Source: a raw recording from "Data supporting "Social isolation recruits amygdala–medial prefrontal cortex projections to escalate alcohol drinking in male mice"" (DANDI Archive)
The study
The authors image neurons of the basolateral amygdala or medial prefrontal cortex in male mice, before or during social isolation, and ask how isolation and the amygdala-prefrontal pathway affect alcohol drinking and neural responses to alcohol and social contact.

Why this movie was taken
It is one of many recordings in a cued two-bottle task and was not chosen for what it shows. A freely moving male mouse (Cohort10-M2-2, P55), not yet isolated, carries a one-photon miniscope over a GRIN lens in the basolateral amygdala. GCaMP7f brightens when a neuron is active. Left: background-filtered fluorescence. Right: the same view as rise above each pixel's baseline (its 25th percentile in this clip), a difference, not dF/F. The clip runs 0 to 59.7 s in 200 frames, about 0.3 s apart, each averaging 3 raw frames. A cue light at 9.8 s (trial 1 of 30) signals about a minute of access to 15% alcohol and water. Recorded licks: alcohol, 51 from 15.2 to 21.1 s; water, 1 at 53.6 s. The mouse is not visible. Contrast is fixed; motion and bleaching are uncorrected. Scale not recorded.

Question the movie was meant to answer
Does the activity of amygdala neurons change around the cue, alcohol licking or water licking, and if so in which cells and when?

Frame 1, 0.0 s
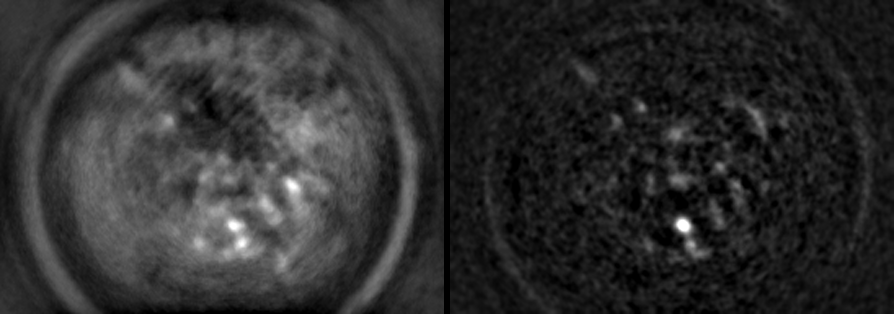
The basolateral amygdala is a mixed network, known from other work to be mostly glutamatergic principal neurons restrained by a minority of GABAergic interneurons. Its principal cells tend to fire sparsely, link cues and tastes to good or bad outcomes, and send that information to prefrontal cortex, striatum and central amygdala. When a neuron here fires a burst, calcium enters through voltage-gated channels, binds GCaMP7f and brightens the soma within a fraction of a second; the signal then fades as calcium is cleared, so each flash is a smoothed record of spiking. The trial will test whether cells respond to the cue light, to a bout of alcohol licking or to a single water lick.

Ten seconds before the cue, the network is mostly quiet but not silent. One neuron in the cluster below the dark, probably vascular, band stands far above its own baseline, so it was probably firing just before or as the clip began. Cells just beside it are only weakly raised. Another neuron in the cluster is bright in the filtered view yet barely above baseline, which fits steady fluorescence from high indicator level or tonic firing. The faint streaks outside the cluster may be tissue movement rather than calcium. This activity precedes any cue or licking in this trial.

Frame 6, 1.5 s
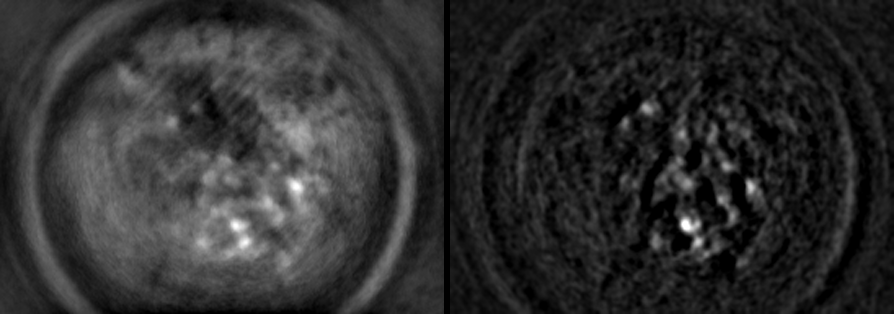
The same neuron below the vascular band keeps a high calcium load for the whole 1.5 s, while the rest of the cluster shows no clear new transient. Once the tissue shift is allowed for, its signal does not decline at all, so the cell is probably adding spikes as fast as pumps and exchangers clear calcium. A single brief burst would probably have faded by now. A few weakly raised cells closer to the band neither grow nor spread, which argues against recruitment of the local network.

The apparent burst across many cells at 1.5 s is mostly displacement of well under a soma's width: somata shift together, bright spots gain dark flanks and the lens rim shifts the opposite way. The mouse probably moved its head, moving the tissue image within the lens. One small spot at the edge of the dark band brightens more than this shift explains, so it may be a neuron starting to fire. The early streaks outside the cluster fade by 0.6 s, consistent with movement too.

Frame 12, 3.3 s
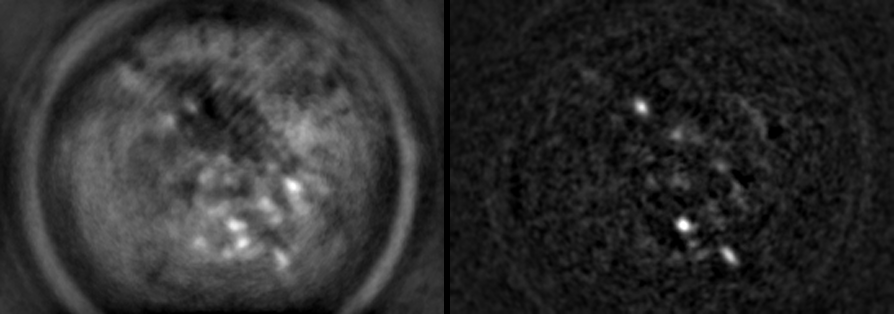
Two more amygdala neurons have become active one after the other, about 6 s before the cue, so this is sparse, unsynchronised firing rather than a network burst. One lies at the edge of the dark band, away from the cluster. With the tissue shift allowed for, it climbs steadily from about 1 s to a maximum at 3.3-3.6 s. A ramp of over 2 s fits a run of spikes adding calcium better than one brief burst. The second, at the cluster's far edge, rises between 2.4 and 3.3 s, fast enough for a spike burst loading GCaMP7f with calcium. Its elongated signal could be soma plus proximal dendrite, or GRIN lens aberration.

The original neuron has lost only about a tenth of its signal by 3.3 s, which strengthens the case for repeated spiking. The bright cell at the cluster's side appears to flare from 2.1 to 2.7 s but vanishes with the displacement, so movement explains it better than firing.

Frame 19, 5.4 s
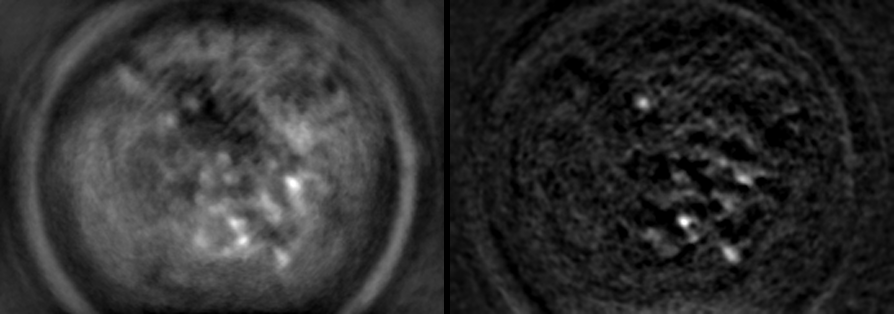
The three active amygdala neurons are now mostly winding down, with no clear new cell joining them, so this pre-cue firing remains confined to a few cells. The elongated neuron at the cluster's far edge fades fastest: it is bright at 3.3-3.6 s, clearly dimmer by 3.9 s and faint by 5.1 s. That fits one short burst followed by calcium extrusion and uptake into stores, with little further spiking. The original neuron and the one at the edge of the dark band dim more slowly and remain well above baseline at 5.1 s. They probably fired longer or are still adding occasional spikes, though a larger calcium load or slower clearance could look similar.

At 5.4 s, the cluster is displaced again, with dark gaps beside its bright spots, probably because the mouse moved its head. The flare at the cluster's side and the far-edge cell's apparent rebound appear only with that shift, so neither is good evidence of renewed firing.

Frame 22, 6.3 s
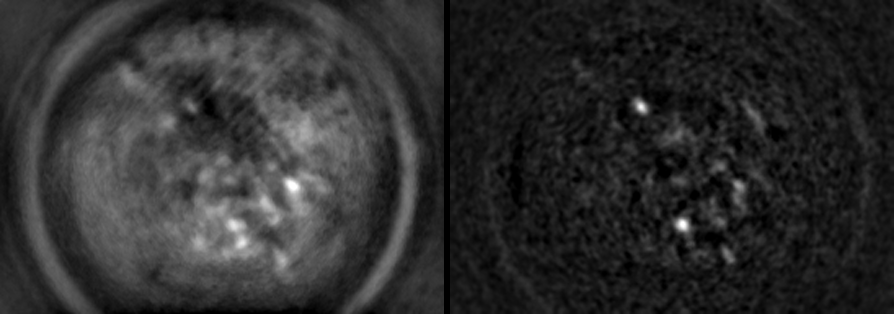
No amygdala neuron clearly starts a new burst by 6.3 s; the original neuron and the one at the edge of the dark band simply hold high calcium about 4 s before the cue. Both look sharper at 6.0-6.3 s than at 5.4 s, but this follows the tissue settling back after its shift. With the shift allowed for, the original neuron changes little between 5.1 and 6.3 s, and the dark-band-edge neuron dips at 5.4 s and then returns to its earlier level. A few extra spikes could be slowing their decline, but a renewed burst is not shown.

The elongated far-edge neuron fades through 6.3 s. A brief rebound at 5.4-5.7 s could be a few late spikes, though it accompanies the displacement. The patches at the cluster's side stay weak and change shape with the shift, so they do not show recruitment. Firing remains restricted to a few cells, and this ongoing activity before the cue must be considered when judging any cue response.

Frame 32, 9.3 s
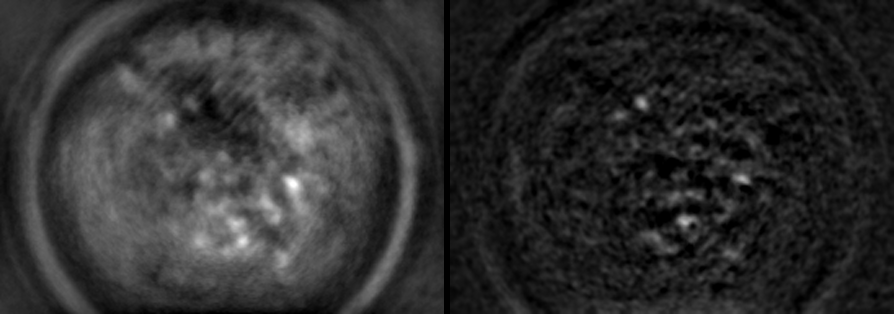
A fourth amygdala neuron becomes active just before the cue while the two long-active cells wind down. It lies beside the dark-band-edge neuron, is barely raised at 7.8 s, then clear at 8.4 and 8.7 s. Its brightening in the filtered view too, and its persistence at 8.7 s when shift artefacts are weak, favour a modest spike burst over movement. Because it starts more than a second before the light, the cue cannot have triggered it. Its closeness to an active neighbour does not show that they are connected.

The original neuron dims gradually from 6.9 s, as expected if calcium clearance now outpaces new spiking, and has lost about half its initial signal by 9.3 s. The dark-band-edge neuron declines more slowly. The far-edge neuron is still fading from its earlier burst.

At 9.3 s the tissue shifts again, so the scattered patches across the cluster are not evidence of anticipatory recruitment, and part of the active cells' apparent dimming in that frame may be displacement.

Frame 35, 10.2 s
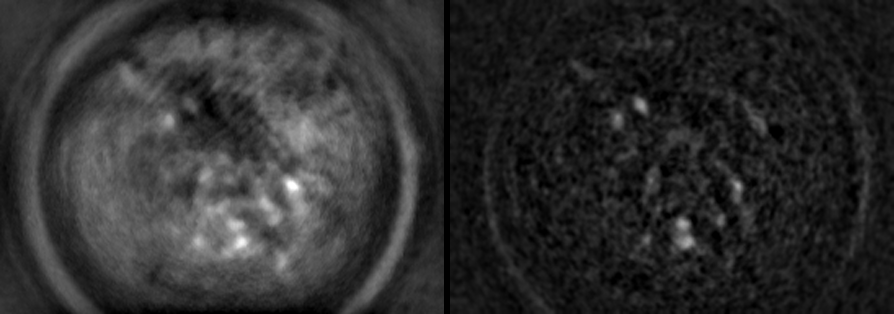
Amygdala neurons appear to switch on just after the cue light, the first candidate cue response in this trial. The new signal lies low in the cluster, immediately beside the original neuron, is only faintly raised at 9.9 s and matches its neighbour by 10.2 s, about 0.4 s after the light. It spans two adjoining positions, so it may be two cells rather than one. That speed fits spike bursts loading GCaMP7f, and in cue-reward learning the activity of amygdala principal cells comes to follow the predictive cue (PMC7529459). However, cells were already firing sporadically before the cue, and this signal adjoins a constantly bright soma, so a small tissue shift could contribute. Whether it persists, and recurs on later trials, will matter.

The original neuron and the pair near the dark band were active before the light and stay raised through it with no clear step, so they show no obvious cue response. Elongated signals at the cluster's side pair with dark flanks at 9.6-9.9 s and weaken as these fade, which favours movement. The light has therefore not recruited the wider network so far.

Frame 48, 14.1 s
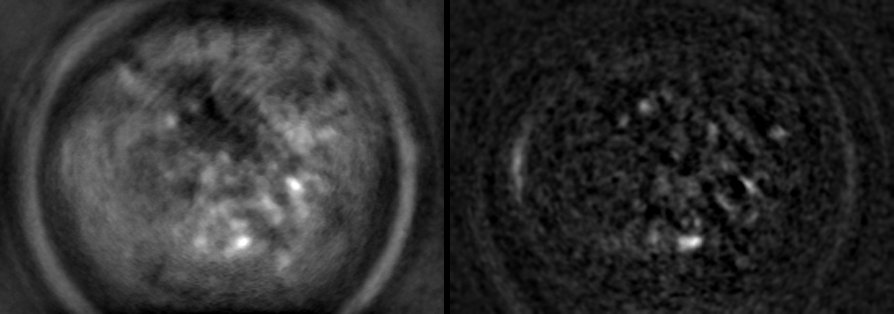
Two adjoining amygdala neurons low in the cluster, which switched on after the cue, now fire strongly and are the best candidate cue response in this trial. Their joint signal climbs from matching the original neuron at 10.2 s to far above it by 10.8 s and is stretched across two somata, the stronger of which I will call the cue-period responder. The signal persists when the tissue is nearly in register, so a real transient is now much likelier than a shift. The responder peaks at 10.8-11.4 s and has lost about half its signal by 14.1 s, while its neighbour fades more slowly. This looks like a burst within the first second or so after the light, followed by calcium clearance with some trailing spikes. Alcohol taste cannot be the cause, because licking starts at 15.2 s; the light, approach or chance remain possible.

An elongated cell at the cluster's side rises over the same second, 10.2-11.1 s, and decays slowly, so it is a second, weaker cue candidate. The original neuron keeps fading, and one of the dark-band pair is weak by 10.8 s while the other persists. The displacement at 14.1 s, probably head movement, exaggerates the responder's dimming in that frame.

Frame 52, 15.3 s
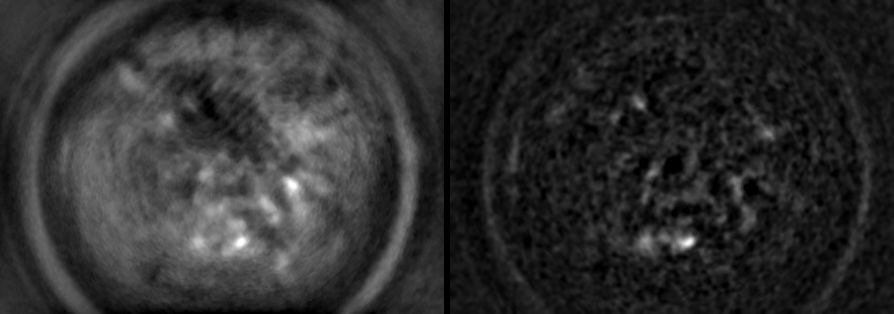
The cue-period pair is already winding down when the first alcohol lick comes at 15.2 s. The responder's calcium has fallen to under half its peak, levelling between 14.1 and 15.3 s, and its slower neighbour now contributes as much of the remaining signal. The main burst therefore came early in the 5 s between light and lick. Occasional further spikes as the mouse approaches the spout are possible, but the mouse is not visible.

Beside the pair, a separate, diffuse signal rises from 14.1 to 14.7 s, when displacement is slight, then starts to fade. This could be a brief burst in one or more out-of-focus neighbours, or in their neurites; it is not at the original neuron's position. It starts before the first lick, so alcohol taste did not trigger it, though approach could have. One dark-band neuron also stays modestly raised.

Paired bright and dark patches at the cluster's side nearly vanish at 14.7 s, then return altered by 15.3 s, as expected from tissue movement. At only 0.1 s into licking, no lick response can yet be judged.

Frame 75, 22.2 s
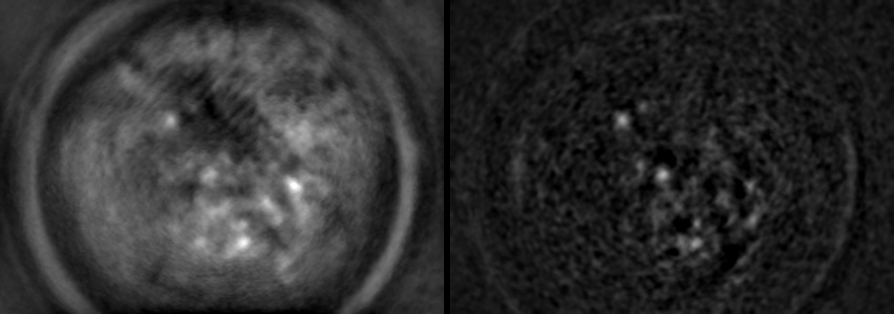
Several amygdala neurons switch on one after another in the last 2 s of the alcohol bout and just after it, whereas the first 4 s of licking bring no clear new onset. The elongated cell at the cluster's side rises at about 19.5 s, one of the dark-band pair between 19.2 and 21.0 s, a compact soma near the cluster's top from 20.4 s and a small soma at its opposite edge from about 20.7 s. The cue-period responder, back near baseline at 21.0 s, fires a fresh, smaller burst at 21.3-21.6 s, within half a second of the last lick at 21.1 s. These rises outlast the small displacements, so they are probably real spiking.

They start over 4 s into licking, too late for a simple first-taste response and probably too early for absorbed alcohol to act. Accumulating taste, the approaching end of the bout, leaving the spout or chance could drive them.

The responder's fall from 15.3 to 21.0 s continues a decline begun about 4 s before licking, so drinking need not have silenced it. The original neuron has also faded to baseline.

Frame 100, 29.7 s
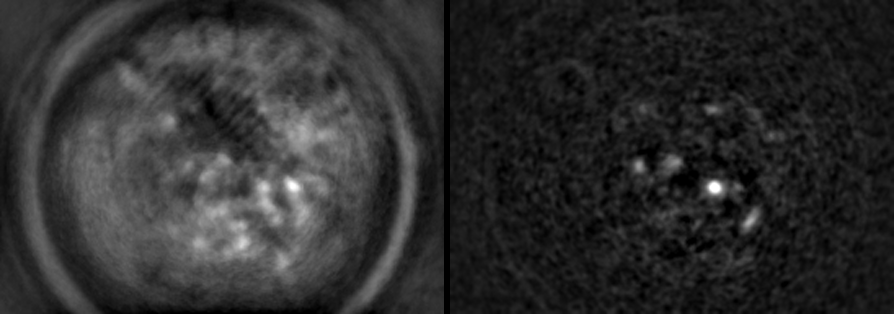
An amygdala neuron in the middle of the cluster fires strongly well after drinking stops, in two steps, so this activity is not locked to the lick bout. It rises between 24.6 and 25.8 s, about 3.5-4.5 s after the last lick, holds, then doubles between 28.2 and 29.7 s. Its first rise comes with a broader patch near the dark band and the elongated far-edge neuron, which brighten within the same second. The second comes with the elongated cell at the cluster's side and the small soma at its opposite edge. The tissue is nearly steady across these onsets, so small groups of cells probably fired together, though one trial cannot separate shared input from coincidence. Post-drinking behaviour, delayed taste signals or spontaneous firing could drive them.

The dark-band cell fades gradually from 22.2 s and is near baseline by 28.5 s, as expected if spiking largely stopped after the bout and calcium was cleared. The compact soma near the cluster's top also fades over several seconds, the slow decay of a real transient rather than the abrupt loss that displacement would give. The cue-period responder returns toward baseline after its brief burst.

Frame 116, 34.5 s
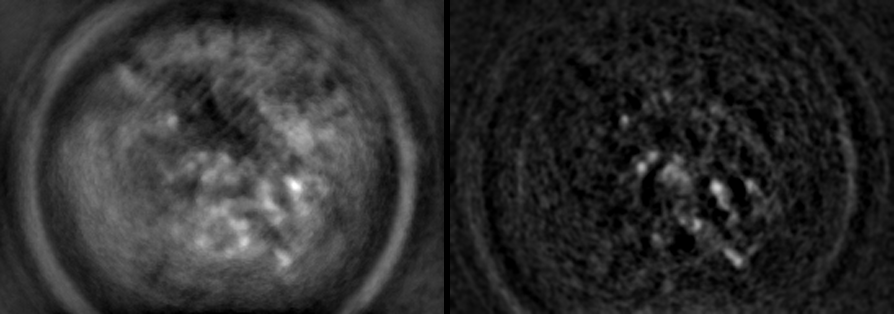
The mid-cluster amygdala neuron winds down after its post-drinking burst while the elongated far-edge neuron, active before the cue, fires again. The mid-cluster signal shrinks gradually from 29.7 s and keeps well over half its height at 33.0 s. For GCaMP7f this is a slow decline, so a tapering train of spikes while calcium is cleared is likelier than one burst that simply stopped. No licks are recorded here, so neither alcohol nor water intake is driving it directly.

The far-edge neuron rises from 33.0 to 33.6 s, starting while the tissue is still in register, and stays raised through 34.5 s, so a real spike burst is likelier than movement. It sits where it did near 3 s, which makes it one cell firing twice about 30 s apart.

The elongated signal at the cluster's side and the small soma at the opposite edge both decay over these seconds, as expected of calcium clearance after their bursts near 29 s. Dark gaps and a doubled lens rim develop by 34.5 s, so the other late patches are probably movement and do not show network recruitment.

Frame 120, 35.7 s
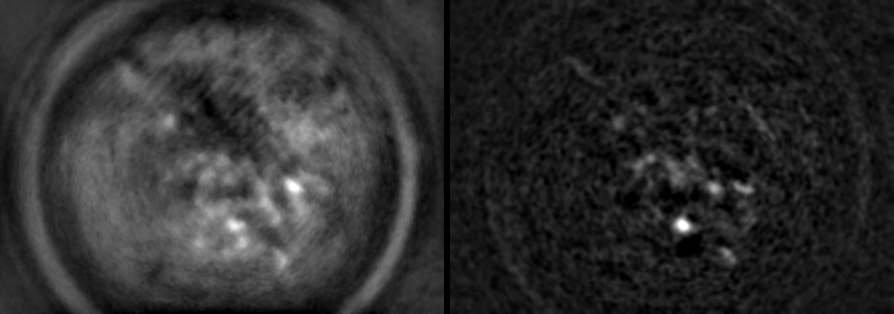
The original amygdala neuron, the one already bright at the start, fires strongly again about 14 s after the last alcohol lick and 18 s before the water lick, so neither intake event directly explains it. The active soma low in the cluster occupies the same place once the tissue shift is allowed for, and it had been silent for some 15 s. Its signal climbs over successive frames from 34.5 to 35.4 s, and its soma brightens in the filtered view too, as expected of a run of spikes loading GCaMP7f. Displacement barely changes over that second, and the cell stays bright at 35.7 s as the tissue settles, so the transient is real. The dark patch beside it should not be read as inhibition of a neighbour, because background filtering around a bright soma or residual displacement could produce it.

The mid-cluster and far-edge neurons keep declining from their earlier bursts. Other patches weaken at 35.7 s along with the doubled lens rim, supporting movement over firing. The bright cell at the cluster's side is slightly raised, but this is still uncertain. Activity remains sparse, with no sign of network recruitment.

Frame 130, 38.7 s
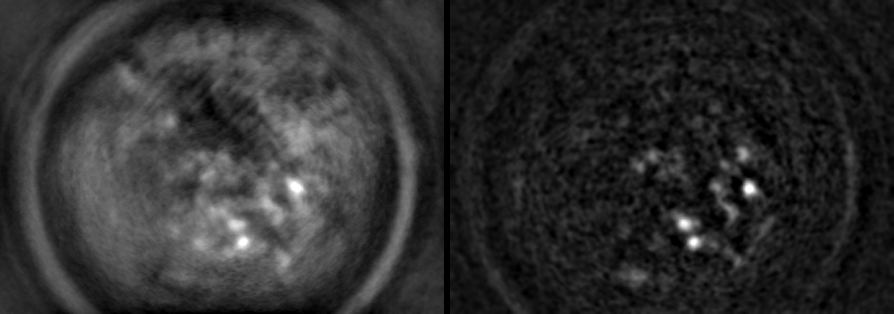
At least three amygdala neurons now have high calcium together, still a small subset, 15-18 s after the last alcohol lick and about 15 s before the water lick. The original neuron stays far above baseline from 35.7 to 38.1 s with little decline, so it is probably adding spikes rather than only clearing one burst. The cell directly beside it joins between 37.2 and 38.4 s, climbing while the tissue is nearly in register, which favours a new spike burst. By position this is probably the slower neighbour of the cue-period responder, now firing without the light, while the responder itself stays quiet. Their staggered onsets do not show that one drives the other.

The constantly bright cell at the cluster's side rises from about 35.1 to 37.5 s and stays high as the dark gaps shrink, so it too is probably firing, and a weaker soma near it rises by 38.7 s. A blurred, probably out-of-focus cell below the cluster begins a slow rise.

At 38.7 s the lens rim and curved streaks reappear, so the other patches and part of the original neuron's slight dimming are probably movement.

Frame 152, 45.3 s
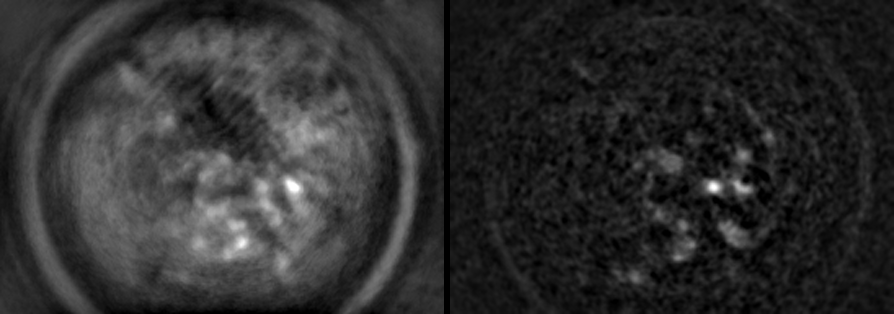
The mid-cluster amygdala neuron, the one that fired at 28-30 s, fires again and becomes the most active cell in view, over 21 s after the last alcohol lick and about 10 s before the water lick. It lies just inside the bright cell at the cluster's side, had decayed to about a third of its earlier peak, and climbs from 42.0 to 43.2 s; its soma brightens in the filtered view too. It stays strong at 44.1 s, when displacement is slight, so a real spike burst is likely. The broad patch near the dark band brightens over the same second and stays raised through 45.3 s, as it had shared this neuron's first rise after drinking.

The original neuron and its neighbour dim gradually from 38.7 s and are weak by 43.2 s, as expected if spiking tapered while calcium was cleared. The side cell also declines slowly, with displacement inflating some frames. The blurred cell below the cluster stays raised. Activity thus passes between small subsets without a recorded lick, though these handovers do not show that the cells are connected.

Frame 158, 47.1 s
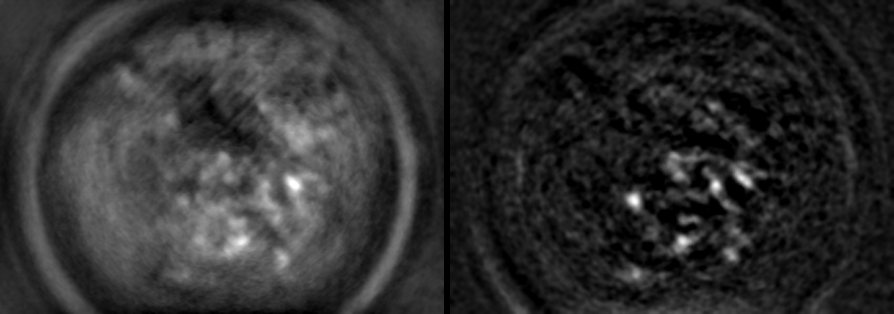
The cue-period responder fires again without any cue, and a neuron at the cluster's edge opposite the side cell also switches on, about 25 s after the last alcohol lick and 7 s before the water lick. The responder rises steeply from 45.3 to 45.9 s, low in the cluster, and holds its calcium through 46.8 s. It lies where it did after the light, and its slower neighbour does not join this time. The cell therefore does not need the light or a lick to fire, which weakens a pure cue explanation of its first burst.

The opposite-edge neuron is weak at 46.5 s and clear by 46.8 s, while displacement is slight, which fits a spike burst loading GCaMP7f; the tissue shift at 47.1 s may inflate its further climb. The far-edge neuron brightens modestly again by 45.9 s. The mid-cluster neuron stays high through 46.8 s, probably still adding spikes. The broad patch near the dark band persists and looks two-lobed, so more than one cell may contribute.

At 47.1 s, widespread dark gaps and a doubled lens rim make the other streaks movement rather than recruitment.

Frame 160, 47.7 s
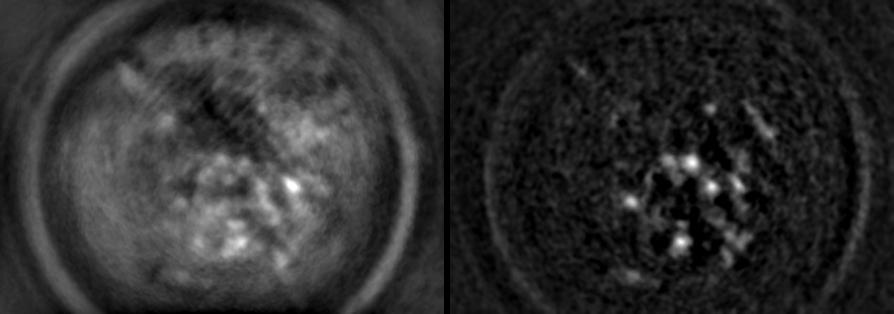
Another amygdala neuron, at the cluster's edge next to the dark band, probably fires a spike burst about 26 s after the last alcohol lick and 6 s before the water lick. It adjoins the broad patch there, is still weak and diffuse at 47.4 s, then is compact and far above baseline by 47.7 s while its partner stays modest. This supports the idea that the patch held more than one cell. However, the tissue offset changes direction in the same step, and the soma brightens only modestly in the filtered view, so better alignment could account for part of the jump.

Three other neurons keep high calcium through that change: the cue-period responder, the mid-cluster neuron and the opposite-edge cell. Displacement alone would be unlikely to spare all three, so their firing looks real, although the opposite-edge cell dims by 47.7 s, fitting some earlier inflation by movement. The side cell is nearing the end of the slow decline that began after its rise at 35-37 s, so its weakening is clearance rather than only the shift.

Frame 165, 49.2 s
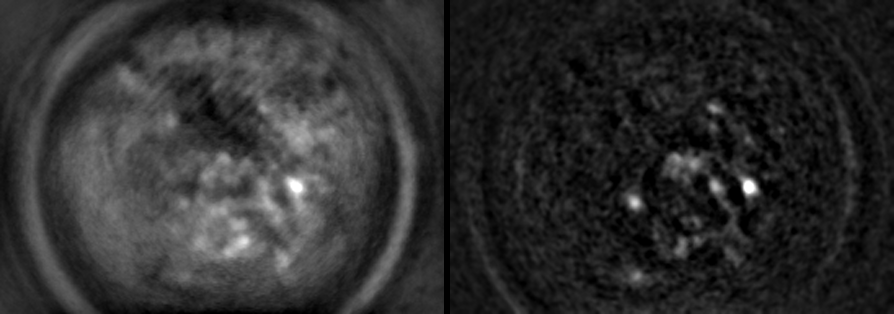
The constantly bright amygdala neuron at the cluster's side fires a second burst, about 27 s after the last alcohol lick and 5 s before the water lick. Its signal roughly triples from 47.7 to 48.9 s and becomes compact while dark flanks and lens-rim doubling fade, the opposite of what displacement alone should do, and its soma brightens in the filtered view. A new shift at 49.2 s may inflate its final jump.

The neuron next to the dark band stays bright through 48.6 s, when displacement is slight, supporting its earlier burst, then dims into the broad patch. The cue-period responder also fades, beginning before the new shift, which fits calcium clearance outpacing spiking. The opposite-edge cell holds its calcium, and the mid-cluster neuron declines slowly. Activity is still changing cell by cell, without network-wide recruitment.

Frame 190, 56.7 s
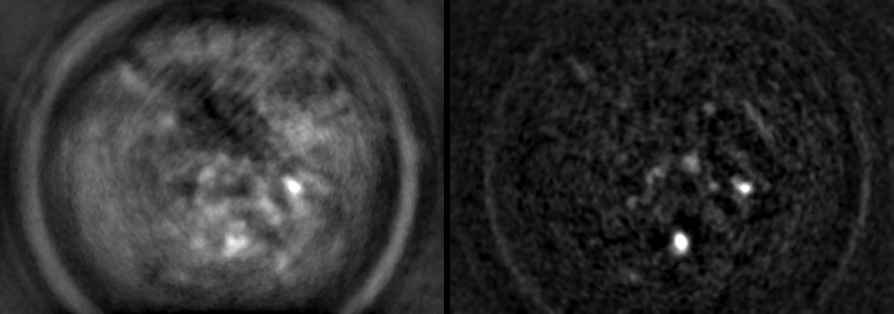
The cue-period responder fires its strongest burst of the clip so far, starting about 2 s after the single water lick at 53.6 s. It is near baseline at 55.5 s, after its burst near 46 s has decayed, then climbs from 55.8 to 56.7 s, with its soma brighter in the filtered view too. Displacement is too slight to explain this jump. The delay argues against a simple lick-triggered response. Delayed taste signals or later behaviour could contribute, but this same cell has fired after the light, just after the alcohol bout and without any event, so chance remains possible.

The side cell holds high calcium from 49.2 to 55.5 s, including when the tissue is nearly in register, consistent with repeated firing, and shows no lasting step across the lick. The opposite-edge and mid-cluster neurons fade, with the decline starting before the lick. The compact soma near the cluster's top, last active at the end of the alcohol bout, fires again from about 52.2 s, over a second before the lick, so the water cannot have triggered it. Movement at 54.3 s could hide a brief immediate response, but no new lasting rise appears between the lick and 55.5 s.

